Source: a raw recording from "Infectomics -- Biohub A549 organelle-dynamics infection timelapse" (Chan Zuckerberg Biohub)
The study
Live A549 human lung adenocarcinoma cells carrying fluorescent organelle reporters are filmed in 3D on Mantis, a combined label-free and light-sheet microscope, with or without flavivirus infection. With this marker there are six uninfected fields (well C1) and six Zika fields (well C2). Fields of one well can overlap.

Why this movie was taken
It is one Zika field (MOI 5, well C2) of a systematic collection on organelle dynamics during infection, not chosen for what it shows. Top panel: green, G3BP1, a cytosolic protein that gathers in stress granules; magenta, an mCherry viral infection sensor. From general knowledge, not the record, such sensors are anchored in the endoplasmic reticulum and move into the nucleus once cut by the viral protease. Bottom panel: label-free phase of the same field, one plane. 66 frames, 10 min apart, about 3 to 13.83 h after infection, assuming the archive's time refers to the first frame. 0.187 µm per pixel. Fluorescence is a projection that may not span the full cell depth, with fixed contrast and gamma 0.7; bright parts can saturate. Bleaching, drift and focus are uncorrected.

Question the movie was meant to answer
Do the distributions of the infection sensor and G3BP1, and the cells' appearance in phase, change over these hours, and if so when and in which cells?

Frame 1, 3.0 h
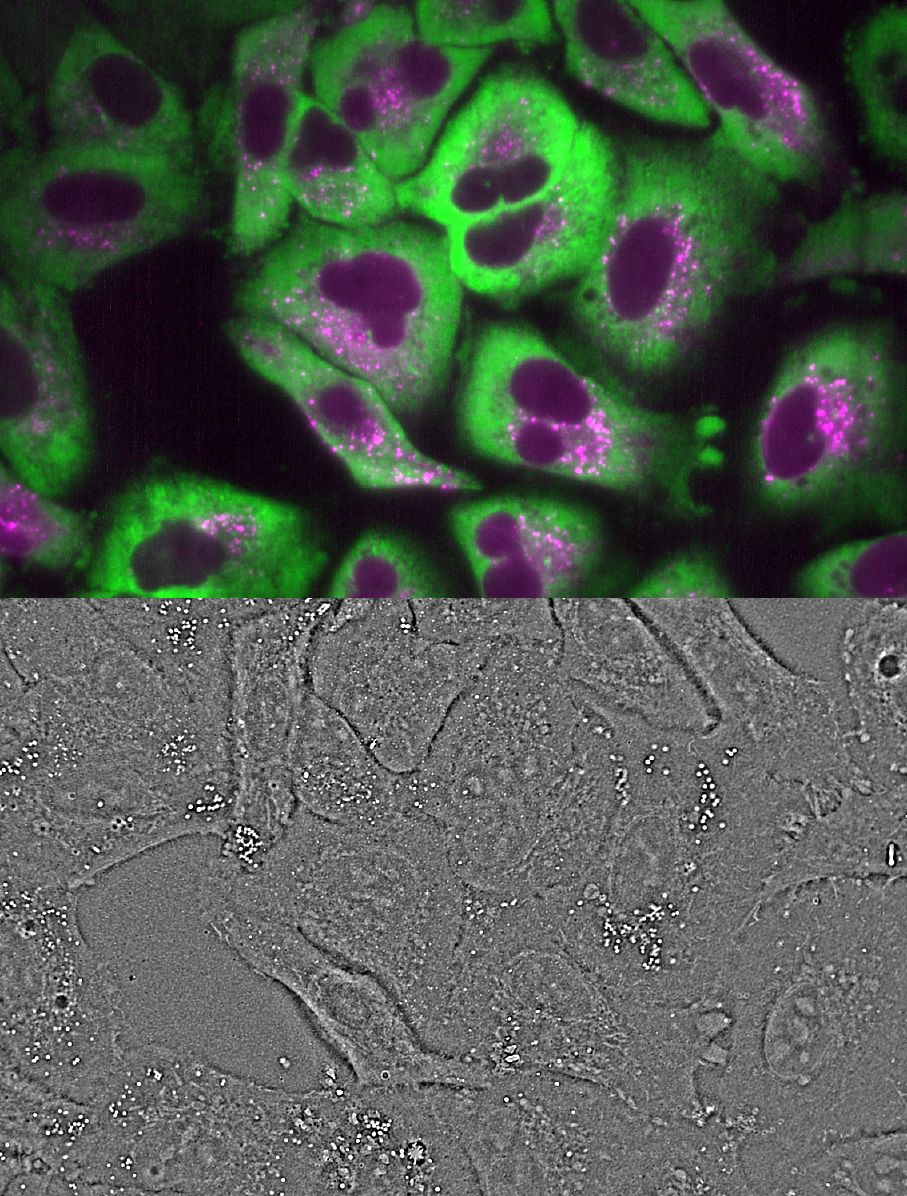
These A549 lung carcinoma cells were given Zika virus at MOI 5, enough for most to take up particles. In flavivirus infections generally, the viral RNA is translated at the endoplasmic reticulum (ER) into a polyprotein, which the viral protease NS2B-NS3 helps cut, and the ER membrane is remodelled into replication sites. The sensor should report that protease by moving into the nucleus. G3BP1 reports a host response: when translation initiation stalls, it condenses with mRNA into stress granules, although flaviviruses often suppress this.

At 3 h neither response is evident. G3BP1 is spread through the cytoplasm and excluded from nuclei, with no clear granules, so translation is probably not broadly arrested; its level varies between cells, likely reflecting reporter expression. The sensor lies mostly in puncta beside the nucleus rather than in an obvious ER network. These may be lysosomes holding degradation-resistant mCherry, or reporter aggregates. Nuclei already carry a weak, even sensor signal, a baseline against which cleavage must be judged, since it could be uncut leakage, background or early cutting.

In phase, the cells are spread and attached, with visible nucleoli and clusters of refractile granules, probably lipid droplets. Several have lobed or paired nuclei, a pre-existing trait of this cancer line rather than a likely effect of three hours' infection.

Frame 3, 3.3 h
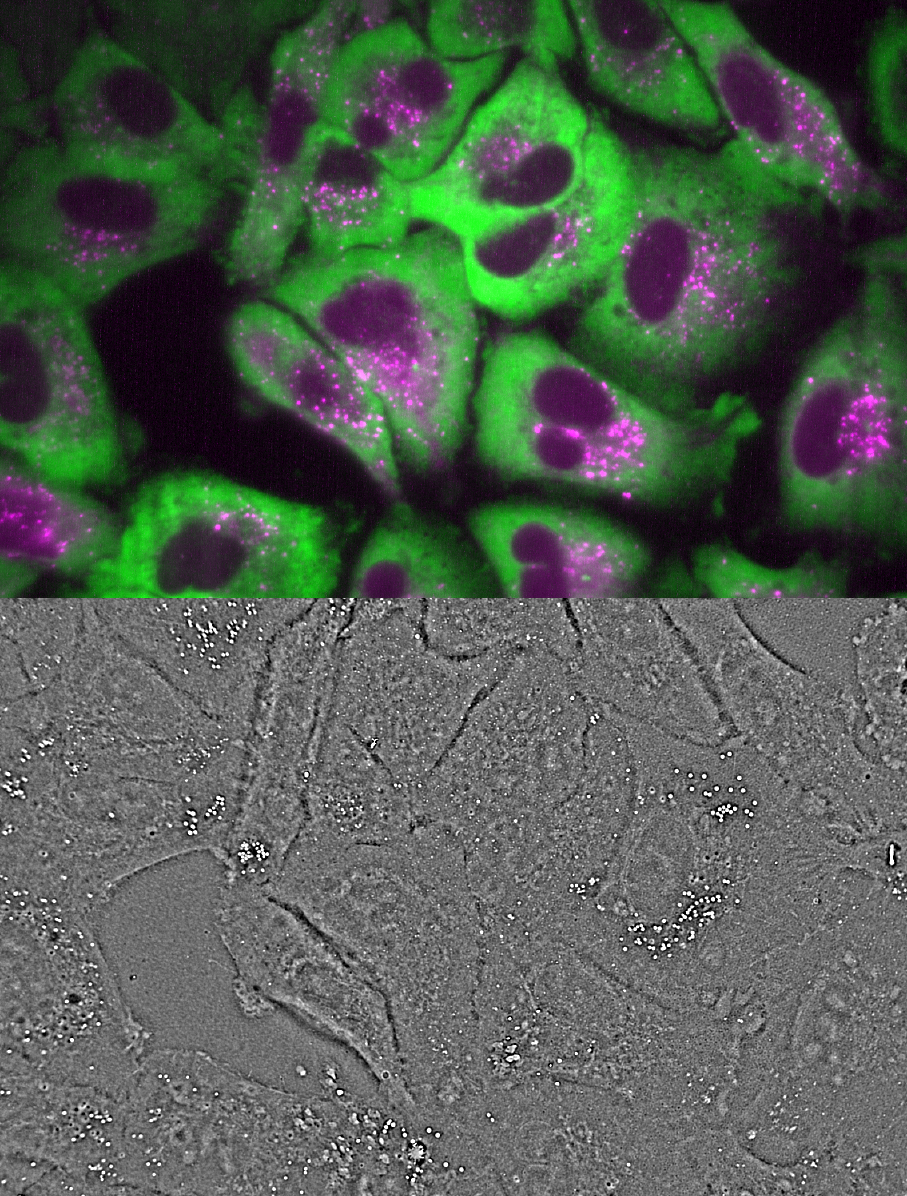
The cells are still behaving as healthy, migrating A549 cells, with no visible infection response. The spindle-shaped cell beside the open gap withdraws its long tail, while its opposite end broadens and its nucleus moves the same way relative to neighbours. That is probably actomyosin contraction and adhesion release at the rear, coupled to protrusion at the front. Phase shows a small ruffled margin extending into the gap.

At the far edge of the binucleate cell, two rounded G3BP1-filled knobs give way to a continuous ruffle-like fringe. They match protrusions in phase, so they are cytoplasm-filled membrane folds or blebs rather than stress granules.

G3BP1 otherwise stays diffuse. The sensor puncta shift and regroup beside the nuclei, as trafficked lysosomes might, but nuclear sensor signal does not clearly rise. Over the lobed nucleus, its hazier border probably reflects overlapping puncta or changed focus, not cleaved sensor entering.

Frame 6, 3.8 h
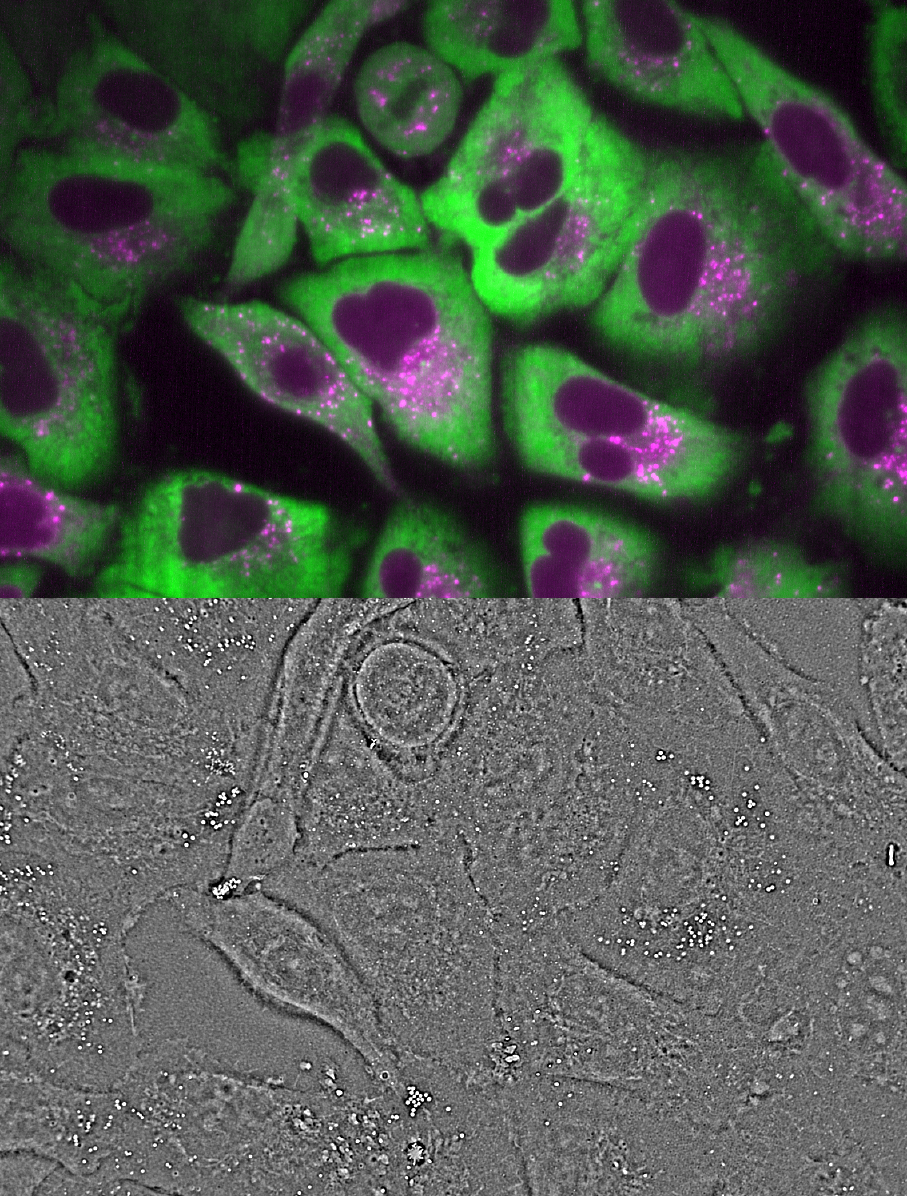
At least one cell is probably entering mitosis, so the cell cycle is still running in this Zika-exposed field. Near the cell cluster, a cell that was flat with a lobed or paired nucleus rounds up within the last 10 minutes. Its nuclear outlines disappear, and G3BP1 now surrounds a dim central bar, probably condensed chromosomes after nuclear envelope breakdown. Cortical actomyosin tension and adhesion loss would account for the rounding. A smooth, unblebbed outline argues against apoptosis, though only division would settle it. Its paler G3BP1 probably reflects a taller cell only partly captured, rather than protein loss.

The spindle-shaped cell loses its ruffle and its broad front draws out to a point, so its earlier front–rear polarity was not stable. The binucleate cell also withdraws its fringe, leaving a remnant that dims.

The lobed nucleus now has a clean border, supporting the overlap or focus explanation. The sensor remains punctate with no clear nuclear rise, and interphase G3BP1 stays diffuse: no infection response is evident.

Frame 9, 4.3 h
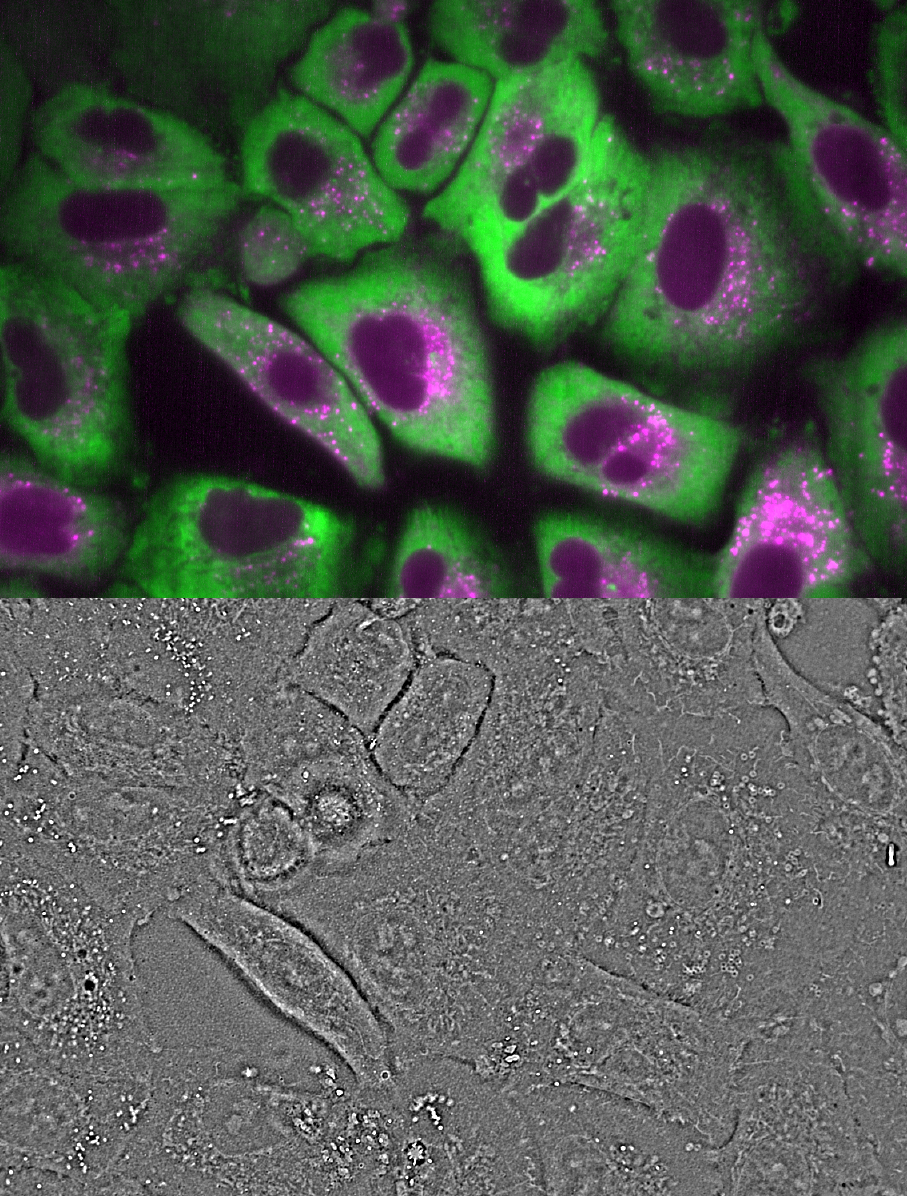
The rounded cell completes division, confirming that its central bar was a metaphase plate. Within 10 minutes two daughters lie side by side with G3BP1 excluded from re-formed nuclei, and over the next 20 they spread and flatten as adhesions rebuild. One daughter's nucleus looks lobed, so division can produce this shape here. Weak nuclear sensor signal in daughters is a poor test of cleavage, because mitosis opens the nuclear envelope.

The long, thin cell beside them withdraws between 4.0 and 4.2 h into a smooth, round body, with two bodies side by side by 4.3 h. A sphere that splits within 10 minutes fits mitosis better than fragmentation or death, although no nuclei are visible yet. Only one body has a clear, dim G3BP1 counterpart; the other lies out of focus in phase and probably above the imaged depth.

A cell with bright sensor puncta advances into view while the binucleate cell blunts its facing edge; its puncta were probably already present. G3BP1 stays diffuse and interphase nuclei show no clear sensor rise.

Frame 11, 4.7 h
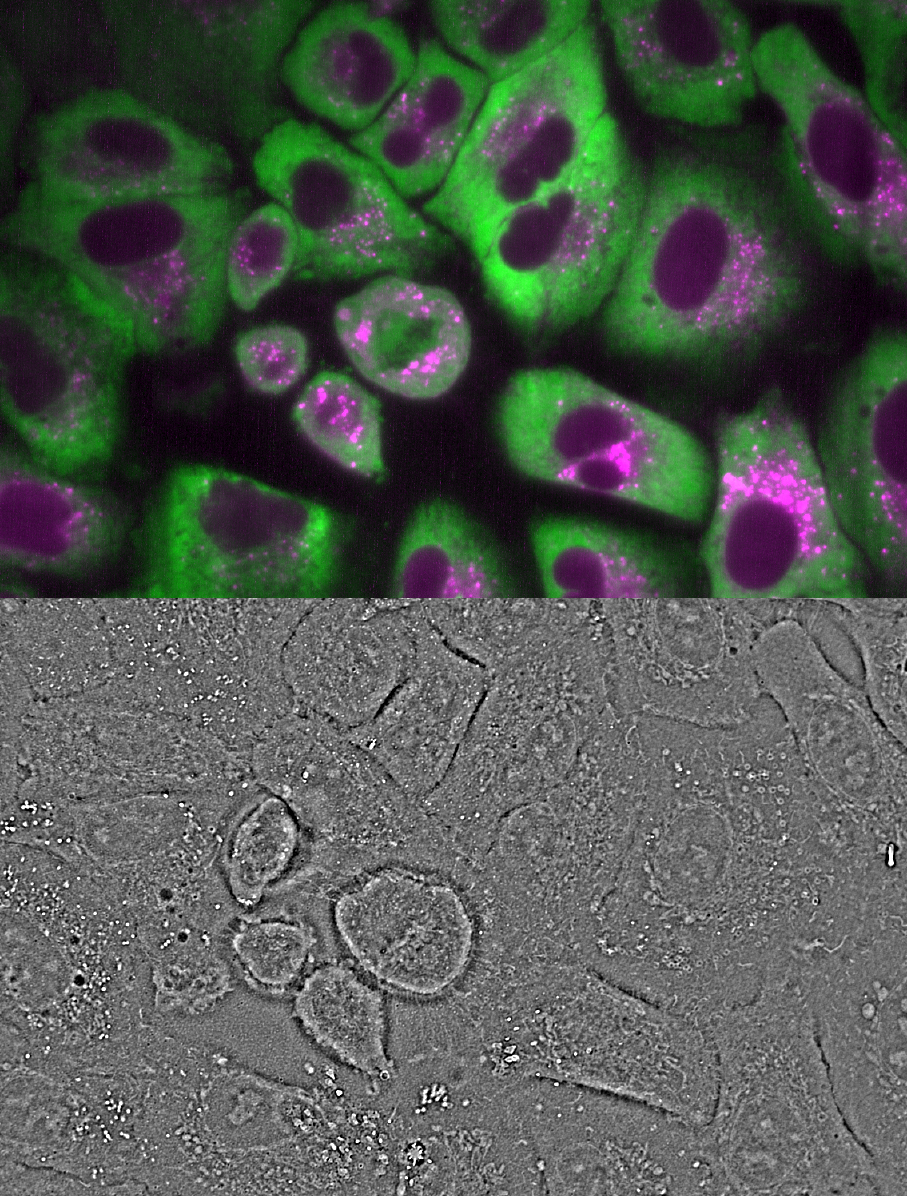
Two more cells enter mitosis, so Zika exposure has not halted cycling in this field. The spindle-shaped cell, still with an intact nucleus at 4.3 h, is a sphere tethered by retraction fibres at 4.5 h. By 4.7 h two small cells replace it, one round and one tapered, almost certainly daughters, although their re-formed nuclei are not yet clear.

The lobed-nucleus cell keeps its nuclear border until 4.5 h, then rounds up and loses it by 4.7 h. G3BP1 enters the central zone around a dim core, probably chromosomes, while sensor puncta stay outside it, as organelles excluded from a spindle would.

The refractile body with dim G3BP1 now elongates and shows a nucleus, so earlier fragmentation or death looks unlikely for it; late mitosis is more plausible. The second body is no longer distinct.

In the binucleate cell, sensor puncta gather between the nuclei, probably by transport toward the centrosome. Interphase nuclei show no clear sensor rise, and G3BP1 forms no granules.

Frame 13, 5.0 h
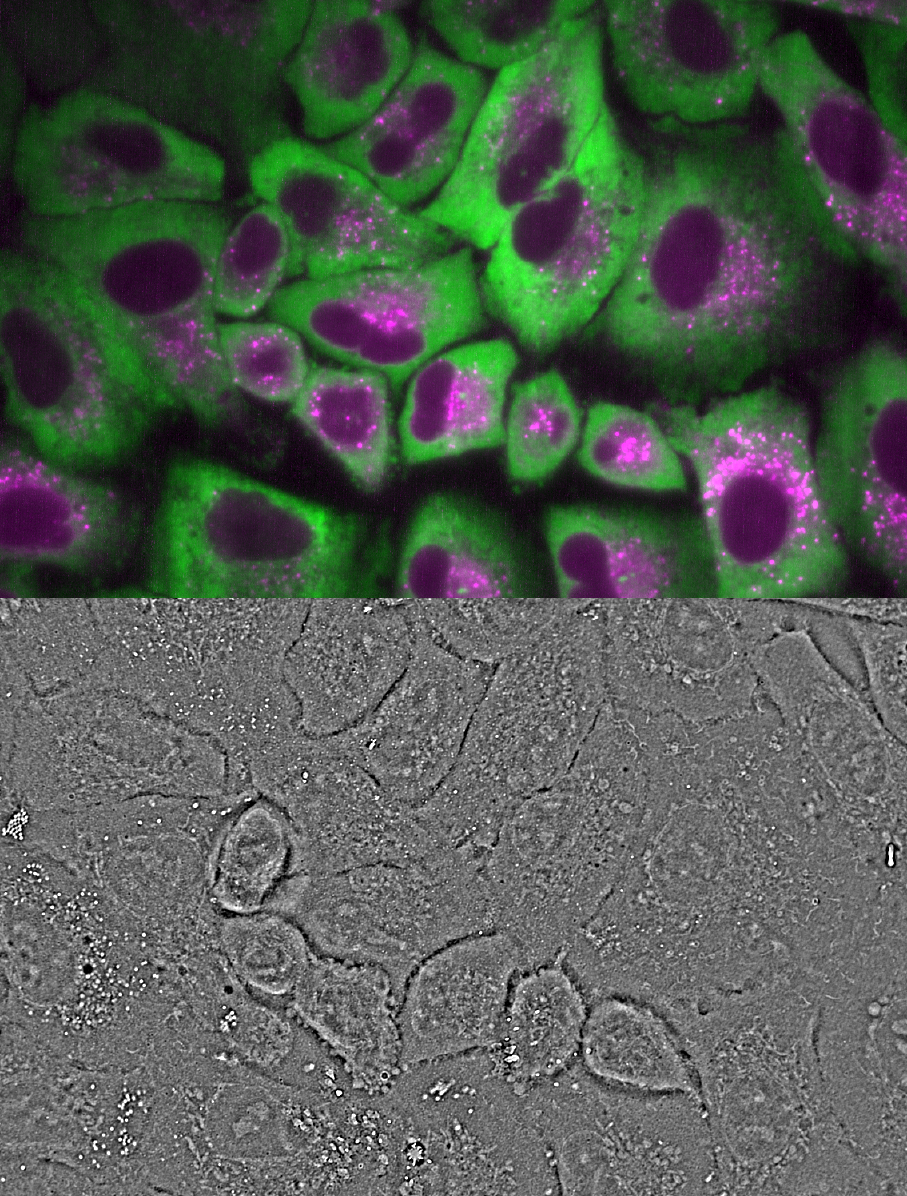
Two more divisions finish, so the cell cycle is still running in this Zika-exposed field. The lobed-nucleus cell, rounded at 4.7 h, has become two flattened daughters by 4.8 h. By 5.0 h both have lobed nuclei with sensor puncta gathered alongside, probably around the centrosome, so the mother's nuclear shape reappears after division. Their G3BP1 looks brighter again as they flatten, supporting the view that its mitotic paleness came from cell height.

The binucleate cell rounds up around a dim core, probably chromosomes, by 4.8 h. By 5.0 h two small cells occupy its place, so both nuclei probably entered one bipolar spindle. That is faster than the roughly half to one hour usual for cultured cells, so either this mitosis is quick or the interval is understated.

The spindle-shaped cell's daughters now show re-formed nuclei, confirming division; the tapered one has small marginal blebs, common as daughters respread. G3BP1 forms no granules, and interphase nuclei show no clear sensor rise.

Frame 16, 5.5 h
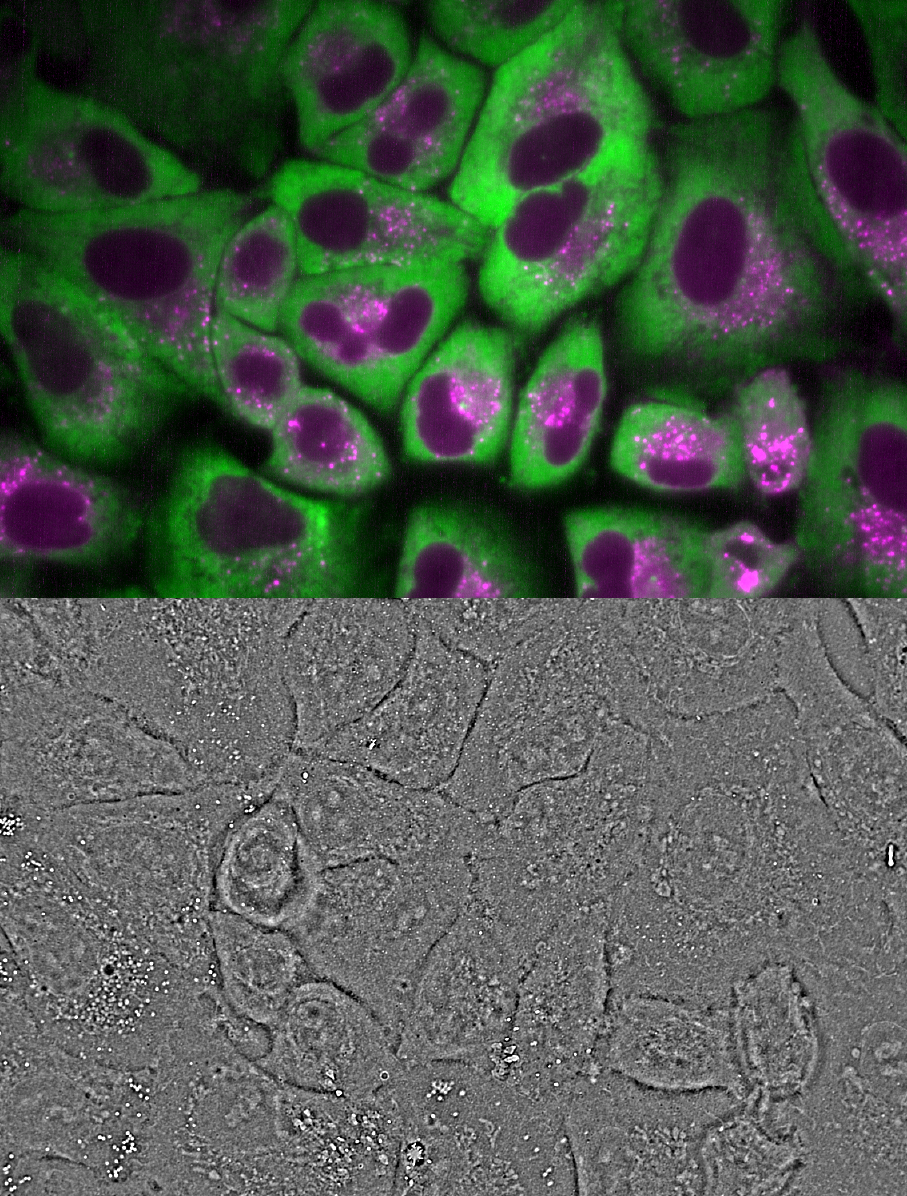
The cell with bright sensor puncta goes through mitosis, so division continues in this Zika-exposed field. Its nucleus is intact at 5.2 h; by 5.3 h the cell has narrowed, its G3BP1 has paled and the nuclear border has given way to a dim core, probably chromosomes. By 5.5 h two small cells share its puncta, joined in phase by what may be an intercellular bridge. Cytokinesis fits better than fragmentation, although re-formed nuclei would settle it. Several cells now have divided within about 20 minutes of losing their nuclear border, which makes an understated frame interval more likely than one unusually quick mitosis.

The binucleate cell's daughters re-form nuclei, confirming division. Each seems to hold one lobed nucleus rather than a pair, supporting a shared bipolar spindle. In one lobed-nucleus daughter, the lobes spread around its central puncta, probably near the centrosome.

G3BP1 forms no granules, and interphase nuclei show no clear sensor rise.

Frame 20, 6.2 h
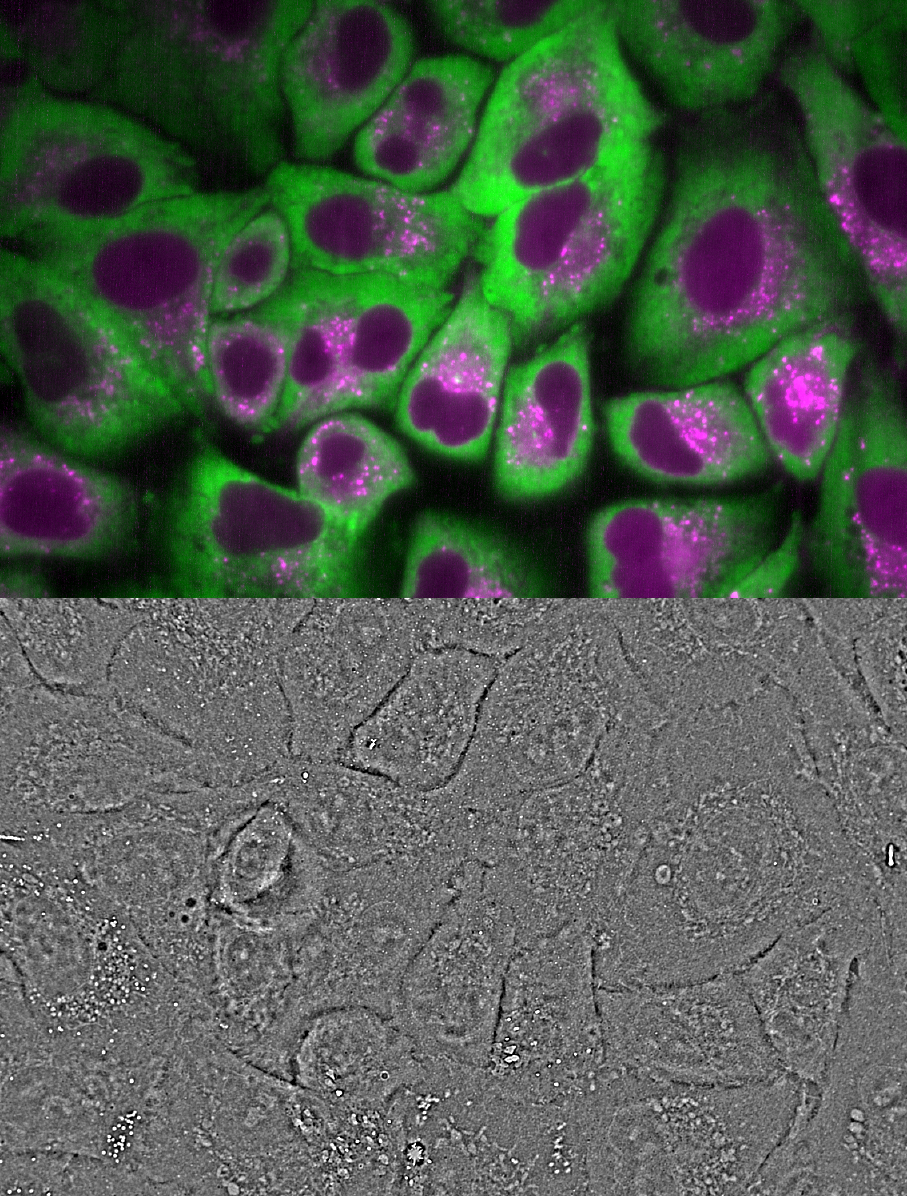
Sensor begins to enter nuclei, the first sign that viral protease may be active. From about 5.7 h nuclear signal climbs steadily in several cells: by 6.2 h it is roughly 1.5 times its 5.5 h level in the large cell, in the lobed-nucleus cell beside the departing daughter and in one of the paired G3BP1-bright cells. The nuclear outlines stay sharp, so overlap or focus alone is a poor explanation, and uninfected nuclei show no such sustained climb. G3BP1 remains diffuse apart from a small isolated speck.

The bright-puncta cell's daughters re-form nuclei by 5.7 h, confirming cytokinesis. Their G3BP1 brightens as they spread; one keeps a dense sensor cluster beside its nucleus, while the other moves away, trailing a thin tail.

In the cell cluster, one small cell stays compact as neighbours close in. From 5.7 h phase shows a bright, out-of-focus rounded body lying over it and outside the fluorescence depth; it may be the sister missing since the earlier division.

The large cell's single G3BP1-free hole was already present at 3.0 h, so it is not evidence of viral vacuolation.

